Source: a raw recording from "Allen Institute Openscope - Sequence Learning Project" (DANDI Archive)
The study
Head-fixed mice on a running wheel passively watch three 2 s natural movie clips (A, B, C) while a two-photon microscope images four visual cortical areas at two depths each. Random-order sessions come before and after training on the fixed sequence A-B-C. The project asks whether cortical neurons come to predict a learned sequence, and whether this is common to several areas.

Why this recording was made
It is one of many, not chosen for what it shows, and may be uneventful. It is a random-order session after three recorded training sessions, 58 min in. Male mouse 680787, 110 days old, awake, expresses GCaMP6f in upper-layer excitatory neurons (Cux2-CreERT2;Camk2a-tTA;Ai93); it brightens when a cell fires. Area LM, 241 µm deep. Left: fluorescence, fixed contrast. Right: the same field as increase over each pixel's clip median (dF/F, black 0%, white +36%); decreases are not shown and flickering speckle is noise. A, B, C or grey follow back to back every 2 s, the first full one (A) at 0.8 s. Running speed averages 41 to 64 cm/s per 3 s bin. 142 frames over 59.26 s, about 0.42 s apart, each averaging four raw frames, so brief events are blurred; smoothed, motion-corrected by the authors, bleaching uncorrected. Pixels 1.2 µm; no printed clock.

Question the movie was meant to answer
Do any cells in this field change in brightness during the minute, and if so, where, when, and with any relation to the clips, grey screen or running?

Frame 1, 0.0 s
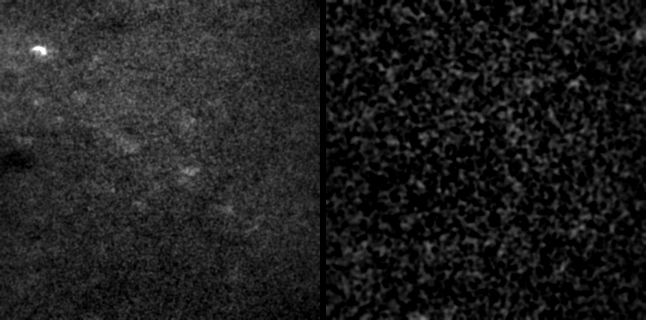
Layer 2/3 excitatory neurons of area LM, a higher visual area, are being watched for spiking while the mouse runs past rapidly changing natural clips. LM neurons receive feedforward input from primary visual cortex, along with feedback and local inhibition. When one fires, calcium enters through voltage-gated channels and binds GCaMP6f, which brightens quickly and then fades over some hundreds of milliseconds as calcium is pumped out, so at this sampling a burst should last only a frame or a few. In other work, running raises the gain of many visual cortical cells, and responses to natural movies are sparse. Here the clips come in random order after training on A-B-C, so a cell could follow a clip's content, respond to a change of clip, track running, or signal a broken expectation.

At this moment, before the first full clip, the population looks mostly quiet. One small, crescent-shaped profile is intensely bright but has no matching dF/F rise, so its brightness is a standing one, perhaps from high resting calcium, heavy indicator loading or an unhealthy cell. A few faint somata or processes stand above diffuse neuropil, and a dark gap at one edge is probably a blood vessel. The dF/F speckle contains no convincing cell-shaped transient.

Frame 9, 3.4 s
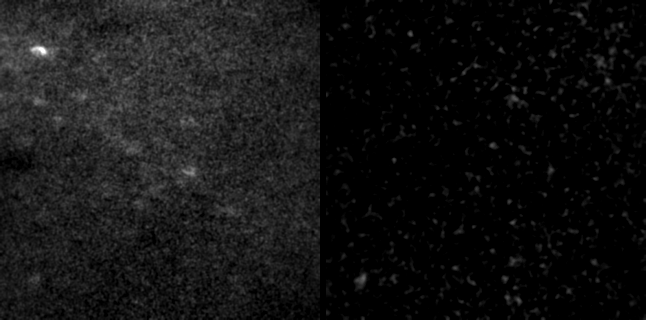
Individual LM neurons fire sparsely and at different times while clips play, and the population quietens once the screen turns grey at 2.8 s. At 0.4 s, late in a B clip, a cell in the middle of the field, beside a steadily visible profile, brightens across a soma-sized patch beyond the +36% limit. Only a faint residue remains by 1.3 s, as expected when a short burst ends and calcium is cleared. During A, at 1.7 s, a second neuron farther along that side brightens, with weaker rises in nearby profiles; nearly all of this is gone by 2.1 s. At 2.5 s, late in A, a soma cut by the field's margin and another toward the bottom edge each rise by about a fifth, then fade across the change to grey. A dim cell near the bottom edge, up about 9%, appears at 2.9 s and persists at 3.4 s.

Running is fast throughout, so it alone does not explain this timing, and single events cannot establish tuning. The diffuse signal falls from about 2% above its median late in A to about 2% below by 3.4 s. That fits neuropil losing patterned visual input, although one grey period cannot prove it. The crescent-shaped profile stays nearly steady.

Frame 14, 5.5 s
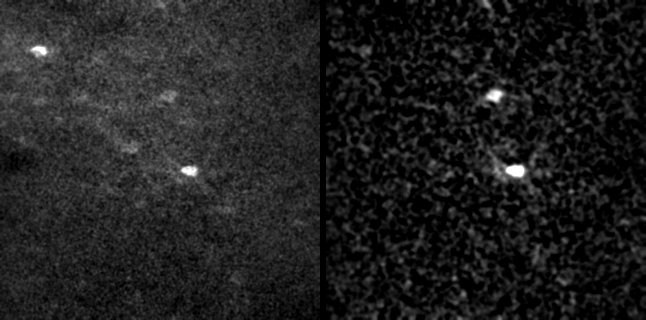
LM stays silent for the rest of the grey screen, then two neurons become strongly active together about 0.7 s into clip C, which starts at 4.8 s. No soma fires convincingly from 3.8 to 4.6 s although the mouse keeps running, so running alone does not drive these cells; the missing visual pattern is the likelier reason for the quiet. The dim cell near the bottom edge has faded by 3.8 s.

By 5.5 s the steadily visible mid-field profile exceeds the +36% limit, showing that it is a responsive cell, and a second, well-separated soma brightens with it. Both were at baseline at 4.6 s, so each probably fired a burst of spikes that let in calcium faster than it could be cleared. A faint streak from the mid-field cell may be a proximal dendrite.

A crescent-shaped patch lights beside the mid-field cell at 5.0 s, near the 0.4 s event, and is gone at 5.5 s. It is probably a neighbour firing first.

Shared drive by clip C is plausible, but one coincidence cannot separate clip content, return from grey or chance. The intensely bright profile rises weakly, by about 7%, from 3.8 to 4.6 s.

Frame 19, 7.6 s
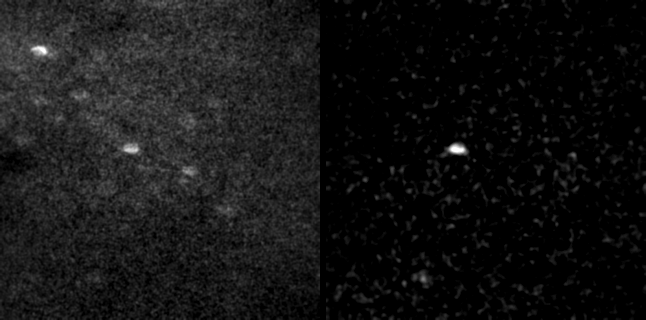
LM's sparse activity passes through changing sets of neurons, and a repeat of the same clip recruits different cells at the same delay. The second soma from 5.5 s has nearly faded by 5.9 s, while the mid-field cell stays strong through 5.9 s and nears baseline by 6.3 s, perhaps because it fired longer or took in more calcium. A neuron near the bottom edge brightens at 5.9 s and fades by 6.3 s. Another at the opposite margin then appears and lasts to 6.7 s, while a soma nearer mid-field rises weakly at 6.3 s, 1.5 s into clip C.

At 6.7 s about six separate sites are weakly to strongly raised and the diffuse signal is about 3.5% above its median, the broadest activity so far, just before clip C ends.

The patch beside the mid-field cell returns weakly at 6.7 and 7.1 s, with both profiles visible at once, which favours a separate neighbour.

At 7.6 s a previously faint soma passes roughly the top of the dF/F range while its surroundings are dim, so this is local firing, probably a burst. This is 0.8 s into a second C, close to the delay at which the mid-field cell fired in the first C; now that cell is silent. Both cells may prefer C, but neither follows it reliably.

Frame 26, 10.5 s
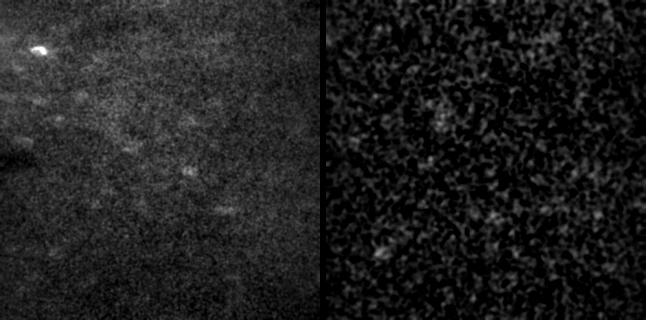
LM's sparse activity passes to new neurons, one of which fires late in clip C and again in the next clip. The soma active at 7.6 s is almost at baseline by 8.0 s, fitting a short burst followed by rapid calcium clearance. At 8.4 s, 1.6 s into C, a different soma rises by about 35%. It is the cell that rose weakly at 6.3 s, 1.5 s into the previous C, so both C presentations have now raised it at nearly the same delay, the first hint of content drive.

That soma falls to about 15% at 8.8 s, then climbs to 25% at 9.2 s in clip A and stays near 20% through 10.1 s. Calcium alone would only decay, so it fired again in A rather than in one continuous run, and it is not exclusive to C.

By 9.2 s another neuron, beside a steadily visible profile, exceeds the top of the dF/F range and stays strong at 9.7 s, then is nearly gone by 10.1 s; a third rises weakly at 9.2 s only. By 10.5 s no soma is strongly active, though one in the lower field rises weakly late in A. Diffuse signal is raised across the field, perhaps shared neuropil activity.

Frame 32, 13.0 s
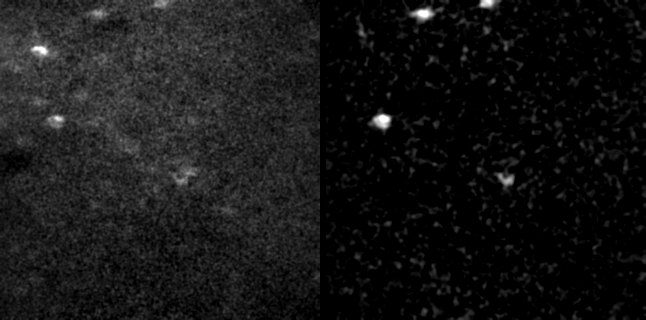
LM quietens in mid-clip, then several neurons become active around the change from clip C to grey at 12.8 s. Little visible firing remains at 11.8 and 12.2 s despite fast running. A soma on the same side as the standing bright profile rises at 12.6 s, before the change, and exceeds the dF/F range at 13.0 s. Its growing signal suggests continued spiking that outpaces calcium clearance, and its onset belongs to the end of C. Two other neurons, at the field's margin, appear strongly only at 13.0 s. They may respond to the clip's disappearance, or to its last moments, since each frame averages about 0.4 s.

The neuron that fired late in the previous C rises weakly, by about 14%, at 12.6 s, 1.8 s into this one. That makes three rises late in three C clips.

The patch beside the mid-field cell fires weakly at 10.9 s, peaks at 11.3 s and is gone by 11.8 s, then returns at 13.0 s. It has now been raised in the first half-second of all three C clips, so early C content could drive it; its 0.4 s event late in B and its return at grey show that it is not exclusive. The mid-field profile stays at baseline and diffuse signal begins to fall at 13.0 s.

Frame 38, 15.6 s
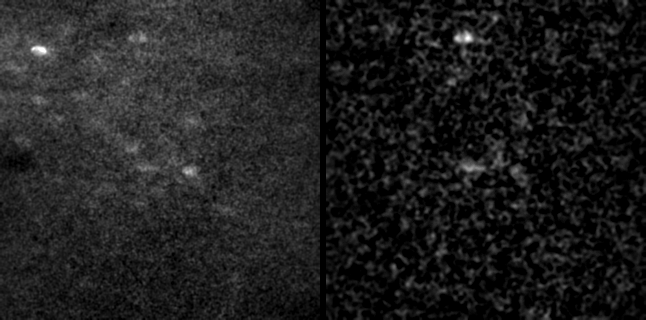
LM falls silent during the grey screen and recruits cells again when clip A begins. All the profiles active at 13.0 s collapse by 13.4 s, leaving only faint residues in the soma near the standing bright profile and in one margin cell. No neuron fires convincingly through 14.7 s although running stays fast. Diffuse signal drops to about 4% below its median at 13.4 s and stays low until 14.7 s.

This repeats the quiet of the first grey period, so loss of patterned visual input probably removes both the somatic firing and part of the neuropil activity that it sustains. Separate cells fade together because their drive ends together and GCaMP6f calcium clears within about a second. The steady profiles keep their places, which argues against tissue movement.

At 15.1 s, 0.3 s after A starts, diffuse signal rises across the field and a soma toward one margin begins to brighten; by 15.6 s it clearly stands out. A weaker, elongated profile near the mid-field cell, perhaps a dendrite, joins it. Diffuse signal thus returns with the clip, as expected if neuropil carries visually evoked input; in V1, neuropil follows visual stimuli more reliably than nearby somata do (PMC5519560).

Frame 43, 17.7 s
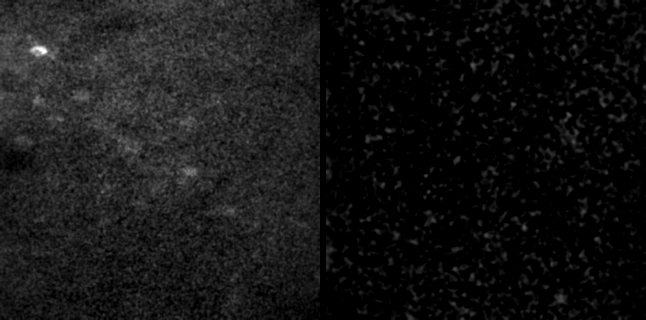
LM's small burst of recruitment peaks about 1.2 s into clip A, then dies out, and the cortex stays quiet when the screen turns grey at 16.8 s. The margin soma that began at 15.1 s passes the top of the dF/F range at 16.0 s, fades by 16.4 s and is gone by 16.8 s. This rise over several frames suggests repeated spiking, followed by calcium clearance once firing stopped. Its two lobes could be cytoplasm around a nucleus that excludes GCaMP6f, or two touching cells firing together.

Other neurons join only briefly: the elongated profile near the mid-field cell is gone by 16.0 s, when a different profile and a distant soma light. Another far soma appears at 16.4 s, 1.6 s into A; it also rose weakly at 10.5 s, at nearly the same delay in the previous A. Such staggered timing fits different cells following different moments of the clip better than one shared onset response.

No soma fires convincingly at 17.2 or 17.7 s. This is the third grey period and again somata are silent and diffuse signal falls, by about 3.5% from its peak in A to 17.7 s, despite fast running. Visual pattern, rather than running, is what the active cells appear to need.

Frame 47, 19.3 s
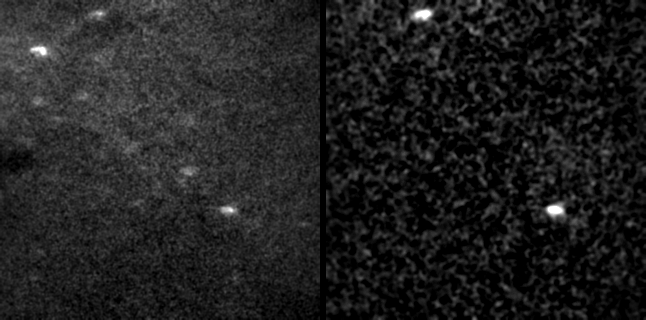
LM's excitatory population stays silent through the rest of the grey screen, then recruits two widely separated neurons as clip B starts at 18.8 s. No soma rises convincingly from 17.7 to 18.5 s. At 18.9 s a previously faint profile beyond the mid-field cell brightens, with a weaker rise near the field's far margin, and by 19.3 s both are compact, soma-sized and near or past the top of the dF/F range. Calcium built up over two samples, so each neuron probably fired a burst or repeated spikes, perhaps driven by the opening of B or by the return of pattern after grey. The margin cell had also lit at 13.0 s, as a C clip gave way to grey, so it may respond to changes as well as to content. The first rise falls too close to the change, given the frame averaging, to prove it followed.

Diffuse signal jumps from about 1% below its median at 18.5 s to 2% above at 18.9 s, much as it did at 15.1 s. Both times a clip replaced grey, which strengthens the view that visual input drives the neuropil. The mid-field profile barely changes, so this is not a large focus shift, and running was already fast.

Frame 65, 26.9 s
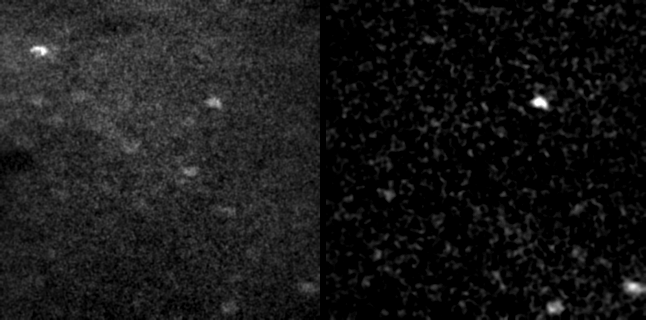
LM's activity keeps passing between small groups, but some neurons return at the same moment of the same clip. Both cells active at 19.3 s are near baseline by 20.6 s, when a different soma is strongly bright, 1.8 s into B. That is the cell which rose late in A at 10.5 and 16.4 s, so it responds late in more than one clip.

The neuron near the mid-field cell that fired 0.8 s into C at 7.6 s fires again 0.6 to 1.1 s into C, reaching about 49% at 21.9 s. It then falls and rebounds at 22.7 and 24.8 s, so these are repeated bursts rather than one slow decay. A second repeater, the 8.4 s neuron, rises by 40% at 22.3 and 22.7 s, again 1.5 to 1.9 s into C, and then more strongly, by 63%, at 24.0 s in B. It is back near baseline by 24.8 s.

A further soma rises at 25.2 s, early in A, and again at 26.5 s. A cell at the margin peaks with it at 26.5 s, late in A, so neither can be a response to the change at 26.8 s; a bottom-edge cell joins them only at 26.9 s. Diffuse signal is raised from 22.3 to 24.4 s and at 26.1 s, both early and late in clips, so it does not track clip onset alone.

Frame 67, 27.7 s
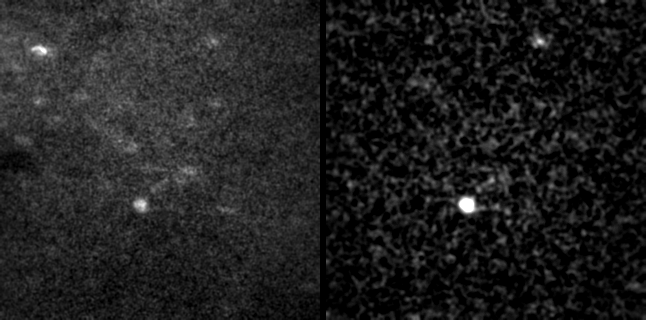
LM's activity passes through three stages within the clip's first second, with different neurons following one another rather than sharing one onset response. The soma strong at 26.9 s is only weakly elevated by 27.3 s, when another neuron on the same side peaks; that second cell is already fading at 27.7 s. The two margin cells weaken at 27.3 s and are gone by 27.7 s. These falls fit short bursts followed by calcium clearance.

A neuron near the mid-field cell is faint at 27.3 s and far above the dF/F range at 27.7 s, so it probably fired a strong burst, about 0.9 s into the clip. Thin streaks run from it, one toward the mid-field cell. They may be dendrites filling with calcium as spikes travel back from the soma, though brief motion could smear horizontal structures. Diffuse signal also rises by 27.7 s, again early in a clip, so shared neuropil input remains plausible.

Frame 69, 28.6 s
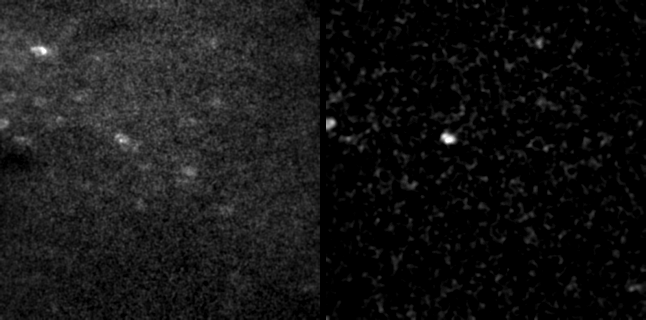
LM's activity moves on again late in clip B, with two newly active neurons replacing the one that fired strongly at 27.7 s. That soma falls from about 68% to 16% in one sample and is near baseline by 28.6 s. This fits a short burst followed by calcium clearance; other bright cells here also lose half or more of their signal in one sample, and the steady profiles do not dim at 28.2 s, so no focus shift is needed. Its streaks vanish with it, as dendritic calcium would, though brief motion is not excluded.

A soma between the standing bright profile and the mid-field cell lights as a crescent at 28.2 s and brightens further by 28.6 s, while a cell at the margin near the presumed vessel climbs in parallel. Both probably keep spiking across these samples. Their onset, about 1.4 s into B, precedes the 28.8 s change, so later clip content or internally generated activity is likelier than an onset response. Diffuse signal falls meanwhile, so these rises are local rather than field-wide.

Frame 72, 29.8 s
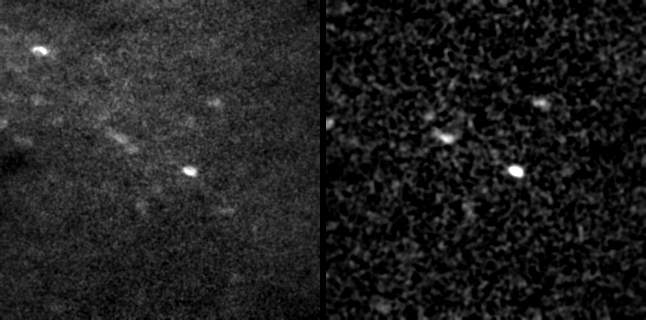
The mid-field neuron fires strongly about 0.6 s into the clip C that began at 28.8 s. It is near baseline at 29.0 s, then passes the top of the dF/F range at 29.4 and 29.8 s, so it probably spiked repeatedly or took in more calcium than it could quickly clear. At 5.5 s it fired at almost the same delay into C and also stayed bright for a second sample. This repeat makes drive by C's content plausible, but the cell was silent in the C clips starting at 6.8, 10.8 and 20.8 s, so C alone is not enough. Its neighbour, which fired 0.6 to 0.8 s into C at 7.6 and 21.4 s, is silent this time. Trial-to-trial variability, or the preceding clip, may decide which cells respond.

The soma that crossed the clip change fades by 29.0 s but brightens again at 29.8 s. A touching profile joins it at 29.4 s; it lit alone at 16.0 s, so it is probably a separate neuron. The cell near the presumed vessel weakens, a distant profile lights only at 29.0 s, and another soma joins at 29.8 s. Diffuse signal rises from 29.4 s, again early in a clip.

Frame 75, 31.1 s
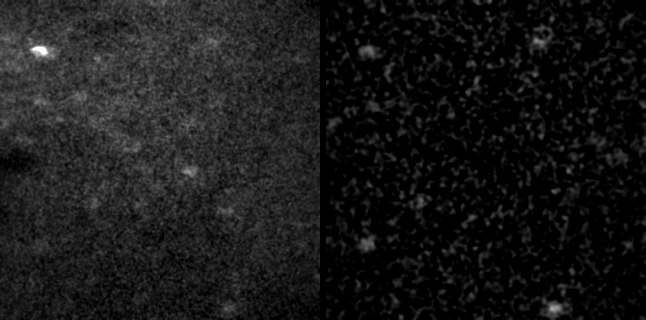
LM's activity moves to other neurons late in clip C, then drops sharply around the change to B at 30.8 s. The mid-field neuron falls to a weak signal by 30.3 s and stays there at 30.7 s, as expected once strong firing stops and calcium is cleared. The elongated soma is gone by 30.3 s.

Meanwhile two well-separated neurons light about 1.5 s into C. One, raised by about 30% and still bright at 30.7 s, is the neuron that rose late in the C clips at 6.3, 8.4, 12.6 and 22.3 s. It has now risen 1.5 to 1.9 s into all five C clips so far, weakly in two, which is good evidence that late C content drives it. The other climbs further through 30.7 s, so it probably kept spiking; it also rose late in the first C, at 6.7 s.

At 31.1 s both are faint. A different neuron near the bottom edge appears 0.3 s into B, with weaker somata elsewhere; the same cell lit at 26.9 s, also just as a B began. Diffuse signal falls while B plays, so clip onset does not always raise it. The standing bright profile rises by about 7% here, but the other fixed profiles do not change with it.

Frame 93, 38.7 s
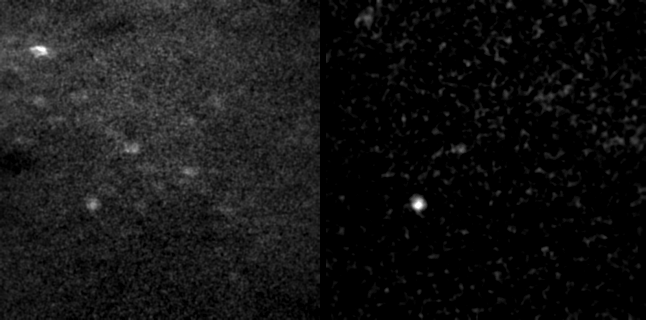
The mid-field LM neuron goes through its strongest and longest activity so far, spanning a clip change. It exceeds the dF/F range at 32.4 s, 1.6 s into B, and stays 57 to 73% above baseline at every sample through 34.0 s in the next C, so it kept spiking for about two seconds. Its onset in B shows that C content alone does not drive it. It declines to baseline by 36.1 s, with a small rebound at 35.3 s.

At 33.6 s thin processes leave its soma in different directions, one oblique. Fainter traces of them appear at 32.4 s, as at 5.5 and 29.4 s, which fits dendrites filling with calcium as spikes travel back. The neighbour that fired early in C at 7.6 and 21.4 s does so again from 33.2 s, and a second cell joins.

The late-C neuron rises by 42% at 34.5 s and by 31% at 38.7 s, 1.7 and 1.9 s into two C clips, extending its record to all seven. These are late-clip responses rather than responses to the following change.

Elsewhere, a soma lights at 31.9 s in B, another at 35.3 s in A, and one near the standing bright profile from 37.0 to 38.2 s, early in C. No cell is active at 36.1 or 36.6 s, so quiet also occurs during clips.

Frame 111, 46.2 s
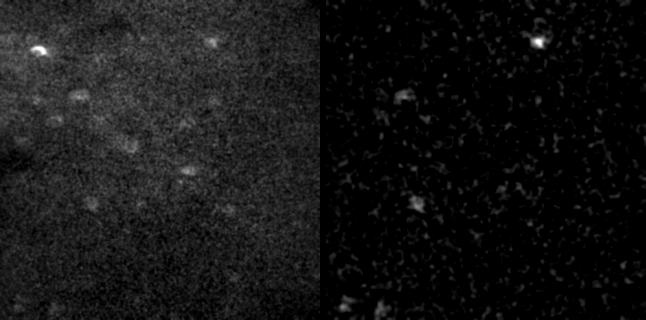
LM neurons that favour clip C respond again as four of the next five clips are C. The neighbour of the mid-field cell, not the mid-field cell itself, reaches about 65% at 39.5 s, with an adjacent soma joining at 39.9 s, and fires again at 43.3 and 43.7 s. These peaks come 0.5 to 1.1 s into C, as at 7.6, 21.4 and 33.6 s. The mid-field neuron stays at baseline at 39.9 s and rises only by about 18% at 43.7 s, so two nearby cells with a similar preferred moment do not share all their drive.

The late-C neuron rises by 36 to 39% at 40.3 and 40.8 s and by 32% at 44.6 s, and begins to climb again by 46.2 s. It also rises in B at 41.6 s, so it is not exclusive to C.

A strong response appears in another soma at 41.6 s, 0.8 s into B, and two neurons near the bottom edge light at 42.4 s, late in B. A distant neuron begins firing at 44.6 s, before the change, and is very bright at 45.0 s, when the 41.6 s soma fires again; by 46.2 s only the distant one remains bright, so it probably kept spiking. Diffuse signal changes little across these clips.

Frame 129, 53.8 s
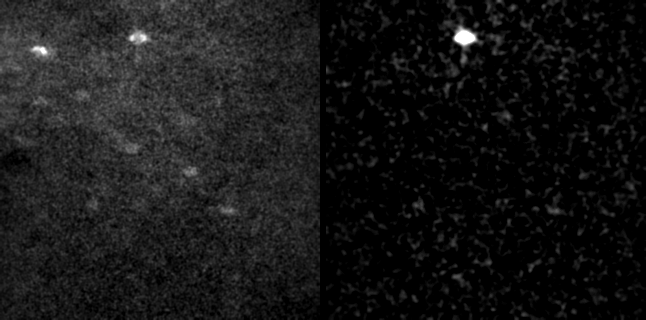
LM's excitatory neurons fall silent during the grey screen, then recruit a new series of cells as clips resume. The soma bright at 46.2 s peaks at 46.7 s, at the end of C, and a margin cell lights at 47.1 s, 0.3 s into grey. The first decays to about 14% by 47.5 s, and no soma is active from 47.9 to 48.8 s. This is the fourth full grey period, and all four have been silent after their first half-second, so the visual clips, not the fast running, sustain the firing.

Two cells light at 50.0 s. The late-C neuron rises by 24% at 46.7 s, 51% at 50.4 s and 35% at 52.5 s, 1.6 to 1.9 s into three more C clips, so it has now risen late in all twelve. The soma of 46.7 s fires again from 50.9 to 51.7 s and at 52.5 s. The early-C neighbour of the mid-field cell rises only weakly at 51.3 s.

At 53.8 s, 1 s into A, a neuron reaches about 65%. It is the two-lobed margin soma that peaked 1.2 s into A at 16.0 s, though it was silent in the other A clips between. Its dimmer centre fits an indicator-excluding nucleus, and a faint process below it may be a dendrite filling with calcium.

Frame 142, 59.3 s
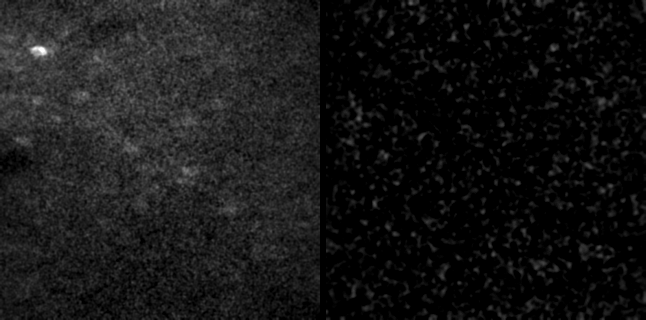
LM's excitatory neurons end the minute with small, changing groups firing during clips, then silence as the last grey screen begins at 58.8 s. The very strong cell of 53.8 s is still up by about 42% at 54.2 s and only a faint residue by 54.6 s, as expected once a burst stops and calcium is cleared. Two widely separated somata are lit by then, just before the change; one is the cell that rose late in A at 10.5, 16.4 and 26.5 s.

At 55.1 s, 0.3 s into B, the bottom-edge neuron lights by about 32%. It also lit at 26.9 and 31.1 s, each time within half a second of a B starting and never at another clip, so early B content or the arrival of B probably drives it.

At 56.3 s, 1.5 s into B, a soma beside a steadily visible profile fires strongly; this cell also fired 1.4 to 1.8 s into B at 28.2 to 28.6 s. Another near the bottom edge fires with it, and both are at baseline by 57.6 s. At 58.4 s, late in A, a neuron beside the presumed vessel lights; it lies about 30 µm from the vessel-side cell of 28.6 s, so it is a different neuron. No soma is active at 59.3 s. Diffuse signal is raised in B at 55.5 s but low in A at 57.6 s.

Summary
Layer 2/3 excitatory neurons of LM receive visual input, feedback and local inhibition. When one spikes, calcium enters and GCaMP6f brightens, then fades as calcium is cleared. Over this minute the population fired sparsely: small, changing groups of one to six cells, most losing about half their signal per sample after a burst. No event recruited most cells.

Two rules emerge. First, somata fall silent during grey: in all four full grey periods no cell was active from 0.5 s after onset, whereas about five in six clip samples at the same delays held at least one active cell. Diffuse signal, probably neuropil, was also about 2% lower in grey. Second, several cells return at the same moment of the same clip. The clearest, first strong at 8.4 s, rose 1.5 to 1.9 s into all twelve C clips, strongly in ten, and sometimes in A or B too. The neighbour of the mid-field cell fired 0.5 to 1.1 s into C at 7.6, 21.4, 33.6, 39.5 and 43.3 s. The mid-field cell fired at 5.5, 29.4 to 29.8 and 32.4 to 34.0 s, and weakly at 43.7 s. The steady structures show no clear focus shift. The standing bright profile varied by only a few per cent.

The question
Yes: cells change, and part of the timing follows the stimulus. Separate somata across the field pass the +36% limit, for example at 5.5, 21.9, 33.6, 39.5, 50.4 and 53.8 s.

Grey: firing stops and diffuse signal falls within about half a second. Two other sessions of this mouse, one with it standing still, show the same drop, so it does not depend on running; a V1 recording in another mouse did not show it, so it is not universal.

Clips: a late-C neuron is well supported. Weaker cases are an early-C neuron, a bottom-edge neuron at B onset, one late in B (28.6, 56.3 s), one late in A or B (16.4, 20.6, 26.5, 42.5, 54.6 s) and one about 1 s into A (16.0, 53.8 s). Responses are staggered through each clip, so there is no general onset response. Whether training shaped any of this cannot be judged from one minute.

Running: speed stayed between 41 and 64 cm/s and activity did not clearly follow it. The effect of running against rest is untested, but running alone did not keep cells firing in grey.

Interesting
1. The late-C neuron answers C twelve times out of twelve, whatever preceded it. It probably detects a feature late in that clip, and its responses in other clips could reflect a similar feature. Confidence is high for the timing, moderate for the cause. Averaging it across the session, and showing C's last second alone or masked, would test this.

2. The bottom-edge neuron lit at 26.9, 31.1 and 55.1 s, 0.1 to 0.3 s into three of six B clips. It fired at both A-to-B changes, the trained order, and at one of three C-to-B changes, weakly. It could carry B's opening scene or an expected transition. Confidence is low with so few trials. Comparing B after A with B after other clips, before and after training, would test it.

3. The mid-field neuron and its neighbour, about 75 µm apart, both prefer the first second of C but seldom answer the same trial; both did clearly only at 33.6 s. In three of four C clips that followed B, each responded, against few of the others. Sequence context or chance variability could explain this. Confidence is low. Sorting C trials by the preceding clip across the session would decide.

4. Thin, differently directed processes brightened with the mid-field soma, most clearly at 33.6 s and more faintly at 5.5 and 29.4 s, suggesting dendritic calcium from back-propagating spikes. Confidence is moderate, since the soma stayed bright at 34.0 s after they faded. Faster, higher-magnification imaging with sparse labelling would test it.

